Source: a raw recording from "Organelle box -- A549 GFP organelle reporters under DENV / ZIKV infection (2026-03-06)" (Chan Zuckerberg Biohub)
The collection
Live A549 human lung adenocarcinoma cells, each well carrying one GFP-tagged organelle marker, were imaged in 3D every 6 h on a spinning-disk confocal in two uninfected wells, a dengue-infected well and a Zika-infected well. With the MAP4 marker there are 18 uninfected, 9 dengue and 8 Zika fields.

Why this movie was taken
It is one uninfected control field, well A1, not chosen for what it shows. Left: GFP-tagged MAP4, marking microtubules, as the archive's maximum projection, which may not span the cells' whole depth. Right: label-free phase of the same field, one plane. There are four frames, at 0, 6, 12 and 18 h after the first; filming began a few hours after virus was added to the infected wells. Scale 0.353 µm per pixel. Fluorescence is reduced in size and shown at fixed contrast with gamma 0.7, so the brightest parts can saturate; no bleaching, drift or focus correction was added. No nuclear or membrane channel is shown. Cells can move, divide or detach unseen between frames, and fields of one well may overlap.

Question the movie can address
Without virus, what do the cells and their MAP4 signal look like at each time point, and what, if anything, differs between frames?

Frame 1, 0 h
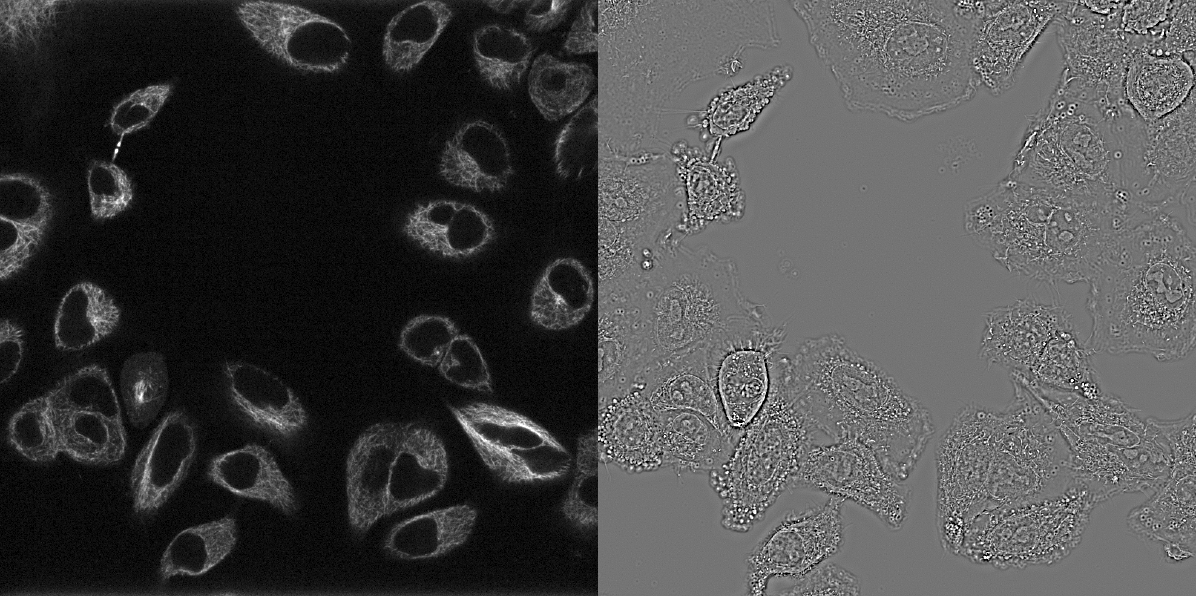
These A549 cells are dividing on a sparse, uninfected monolayer, with most in interphase and at least two division stages visible. MAP4 binds along the microtubule lattice and stabilises it, so GFP-MAP4 reports the tracks that carry organelles and position the nucleus, and that are rebuilt into a spindle at mitosis. In other cells Zika rearranges microtubules into a cage around its replication compartment [PMC8699624]; this well shows what growth and time alone do.

In interphase cells, MAP4 labels a fine mesh that surrounds a dark nucleus and is often densest on one side of it, probably near the centrosome. One elongated profile has brighter, bundled filaments, perhaps from higher expression; phase shows two nuclei in it, so it is a binucleate cell or two closely pressed cells. Detectable MAP4 fills only about a quarter of the area the cells cover in phase, so the projection probably misses much of the thin basal lamella.

One cell is in mitosis: it is refractile and has drawn in to a teardrop, its interphase mesh is gone, and MAP4 is concentrated in a compact, spindle-like focus amid diffuse signal. Elsewhere, two small sister cells are in late cytokinesis, joined by a bridge whose two bright MAP4 segments, about 3 µm apart, flank a narrow gap, as expected for bundled microtubules on either side of a midbody. Both sisters already have interphase networks, while abscission is still incomplete.

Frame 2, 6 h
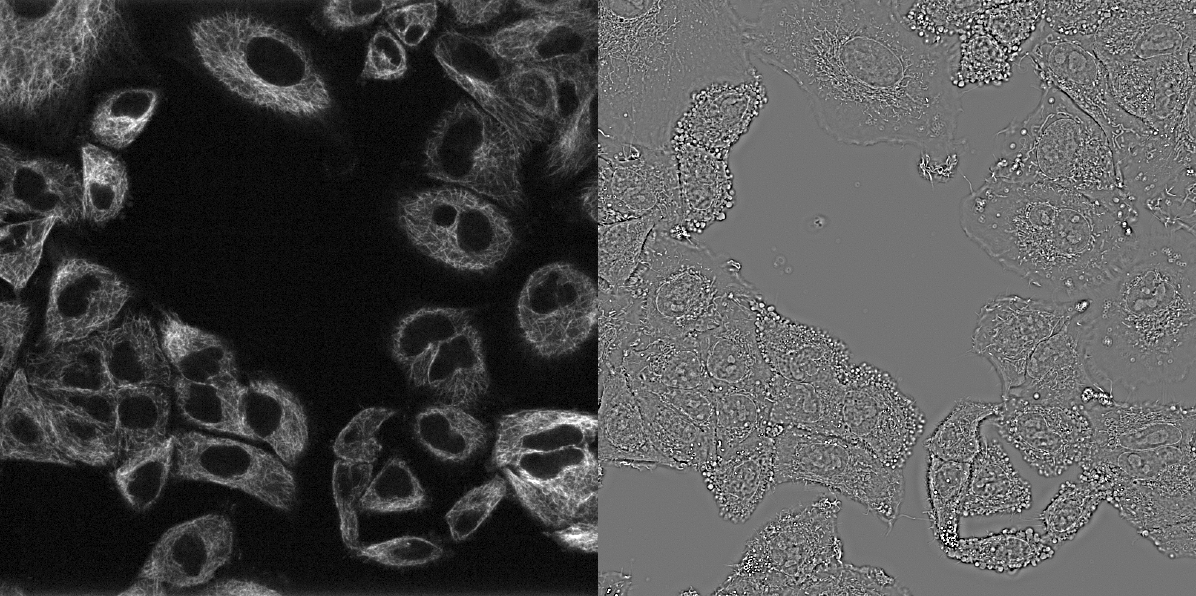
The population has kept dividing and spreading, and its interphase microtubule networks remain intact. The sisters seen in late cytokinesis no longer show a MAP4-labelled bridge, so abscission has probably finished, though the cut itself fell between frames. They now lie side by side, and each has its densest mesh on the side facing the other; at 0 h it lay mostly away from the bridge. In other epithelial lines centrioles reach the bridge only occasionally, depending on cell line [PMC2893098], so ordinary repolarisation is an equally good explanation.

The spindle-bearing cell is gone, and flat interphase cells form a tighter sheet at its position. Six small cells form a ring where three nuclei lay at 0 h, and two small, beaded cells now touch near the top edge where one larger cell lay. Both changes suggest divisions between frames, although migration could contribute. No clear spindle is visible now.

MAP4 filaments reach further outward in nearly every cell, and a large, previously faint cell shows a distinct network. The area with detectable MAP4 doubles while the area the cells cover rises only from about 63 to 72%, and brightness within the labelled area barely changes. Uninfected fields in both wells make a similar step over these hours. Spreading or settling contributes, but a projection nearer the base could explain much of it, so this is not evidence of more microtubules.

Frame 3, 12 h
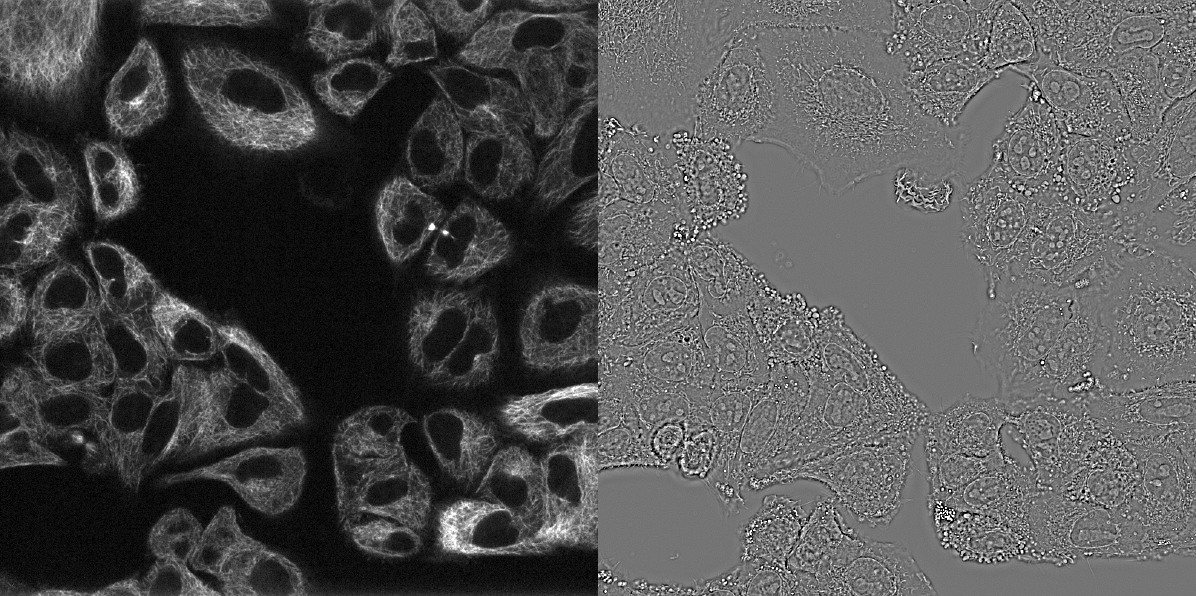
The uninfected cells are still dividing and closing the open space between them. Beside the gap, two sisters are joined by a bridge with two intense MAP4 spots about 5 µm apart, flanking a narrow gap: a second late-cytokinesis pair with a probable midbody. At 6 h a single cell with two unequal nuclei lay there, so it is the likely parent, though its mitosis went unseen. Both daughters already have interphase meshes. Directly above them, two touching cells of similar size occupy the place of what was one cell with one large nucleus at 0 and 6 h, so that neighbour has probably divided too.

At the edge of the left sheet, phase shows two small, touching round cells. MAP4 forms two bright foci about 4 µm apart, one on each side of their contact, resembling the bundled microtubules that flank a young midbody. They are therefore probably a pair in cytokinesis, standing partly above the projected slices; dying cells are less likely but not excluded.

The ring of cells has packed into a near-continuous sheet. Along the free edge of the left sheet, cells have lengthened, with MAP4 filaments aligned along the margin, probably as neighbours pull and spread. The upper of the sisters bridged at 0 h has flattened, and a bright MAP4 focus beside its nucleus supports a centrosomal origin for such dense regions. The other sister remains compact.

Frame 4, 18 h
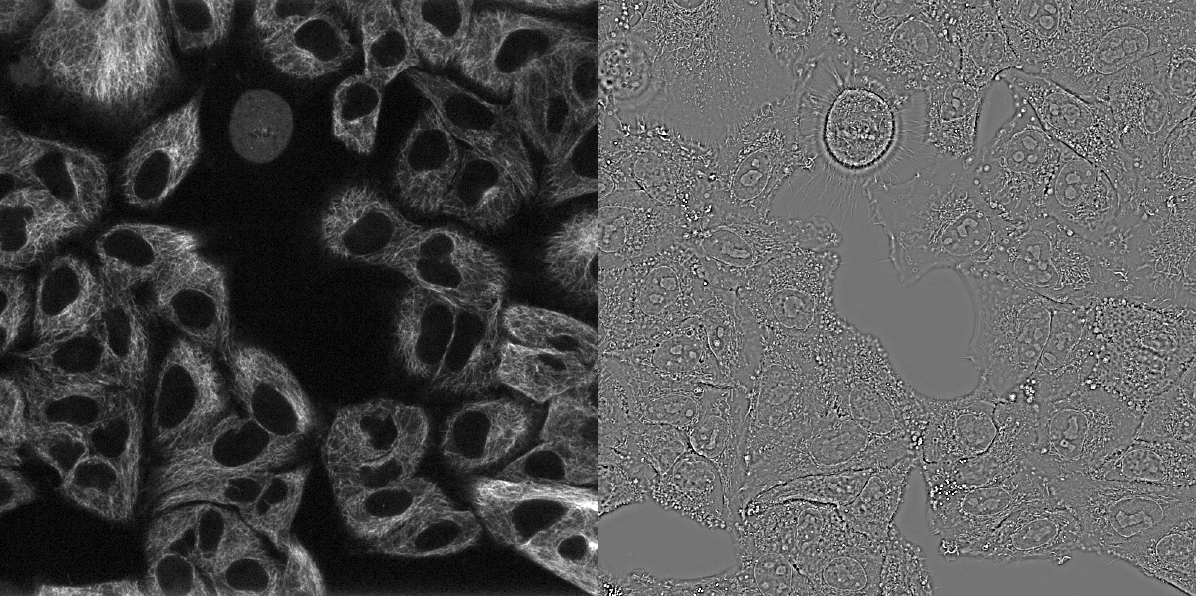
The uninfected cells are still entering mitosis while they fill the remaining space. Near the top, a rounded cell about 20 by 24 µm stands on radiating retraction fibres, where a large spread cell, its likely predecessor, lay at 12 h. Its interphase mesh has gone, and diffuse MAP4 fills it without a nucleus-shaped void, suggesting nuclear-envelope breakdown. In other systems, mitotic phosphorylation weakens MAP4's grip on microtubules [PMC7479186], which could explain the diffuse signal. A few short central filaments lie beside a row of darker patches, and phase shows a band of granules at the same place, so they may be spindle and aligned chromosomes.

A second round cell has appeared over the large flat cell at the upper-left edge. It is out of focus in phase, so it stands higher, and only a faint, diffuse MAP4 disc is caught. It may be mitotic, but a loosely attached or dying cell would look similar.

The 12 h bridge is no longer visible, so abscission has probably finished. The likely sisters have moved so that one spreads into the gap; their meshes still meet at a narrow zone, so full separation is not shown. Flat cells with meshes occupy the site of the round pair in the left sheet, favouring recent division over death.

At that sheet's edge, some filaments now fan outward, consistent with cells spreading into open space. Interphase networks otherwise remain intact, giving an uninfected baseline of growth and crowding.

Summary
These uninfected A549 cells keep an interphase microtubule mesh around the nucleus; from other work, this mesh carries organelles and positions the nucleus. They dismantle it to divide and rebuild it in the daughters. At 0 h one refractile cell concentrates MAP4 in a spindle-like focus, while two sisters remain joined by a bridge, yet already have interphase networks. By 6 h that bridge is gone and the sisters lie together; groups of small cells replace larger ones, and no spindle is visible. At 12 h a second bridged pair appears where a cell with two nuclei lay, the neighbour above has probably divided, and a round pair in the left sheet has two MAP4 foci flanking its contact, as in cytokinesis. By 18 h both bridge and foci are gone and interphase cells occupy both sites. A large cell near the top has probably rounded into mitosis, with diffuse MAP4 and retraction fibres; a second round cell at the edge is less certain. Division, spreading and probably migration together raise the covered area from about 63 to 89%. Abscission and most mitoses fell between frames.

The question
The movie answers this clearly for appearance and partly for the causes of change. Most cells at all four times have a continuous MAP4 mesh around a dark nucleus, often denser on one side. Division stages differ between frames: spindle and bridge at 0 h, none evident at 6 h, a bridge and a probable cytokinetic pair at 12 h, mitotic rounding at 18 h. Crowding increases at every step. The MAP4-labelled area doubles from 0 to 6 h while covered area rises by about a seventh; three other uninfected fields, in both wells, show the same kind of step (about 50 to 60%). Early settling or a projection nearer the base could cause it, so it should not be read as new microtubules. One field at six-hour intervals cannot give division rates, microtubule quantity or well-to-well variation, and makes no comparison with infected cells.

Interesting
1. The likely parent of the 12 h bridge had two unequal nuclei at 0 and 6 h, outlined in phase at 6 h and sharing one MAP4 mesh. A binucleate cell may have divided in two; in other lung cells such bipolar divisions can yield near-tetraploid daughters [PMC5355243]. Moderate to high confidence in two nuclei, low in ploidy and lineage. Test with a DNA label, a membrane marker and imaging every 5–10 min.

2. Unusually bright, bundled MAP4 recurs in one group of cells, beginning with the two-nucleus profile, at all four times, about 1.3 to 1.6 times the mean of the other labelled cells. Inherited high expression could be bundling microtubules, as EGFP-MAP4 favours thick bundles in neuroblastoma cells [PMC10232483]. Saturation is negligible, but thickness is not excluded: the compact sisters are as bright at 6 h. Low to moderate confidence, since lineage is untracked. Test by tracking clones and comparing tubulin staining and nocodazole resistance with GFP level.

3. Phase shows bead-like granules or blebs crowding the rims of compact cells, most at 6 and 12 h and fewest along free edges at 18 h. At 12 h the flattened sister from the first pair has lost its beads while its compact sister keeps them, so cell spreading probably matters and focus alone cannot explain the difference. Low to moderate confidence. Test with membrane and lipid-droplet dyes, phase z-stacks and blebbistatin.

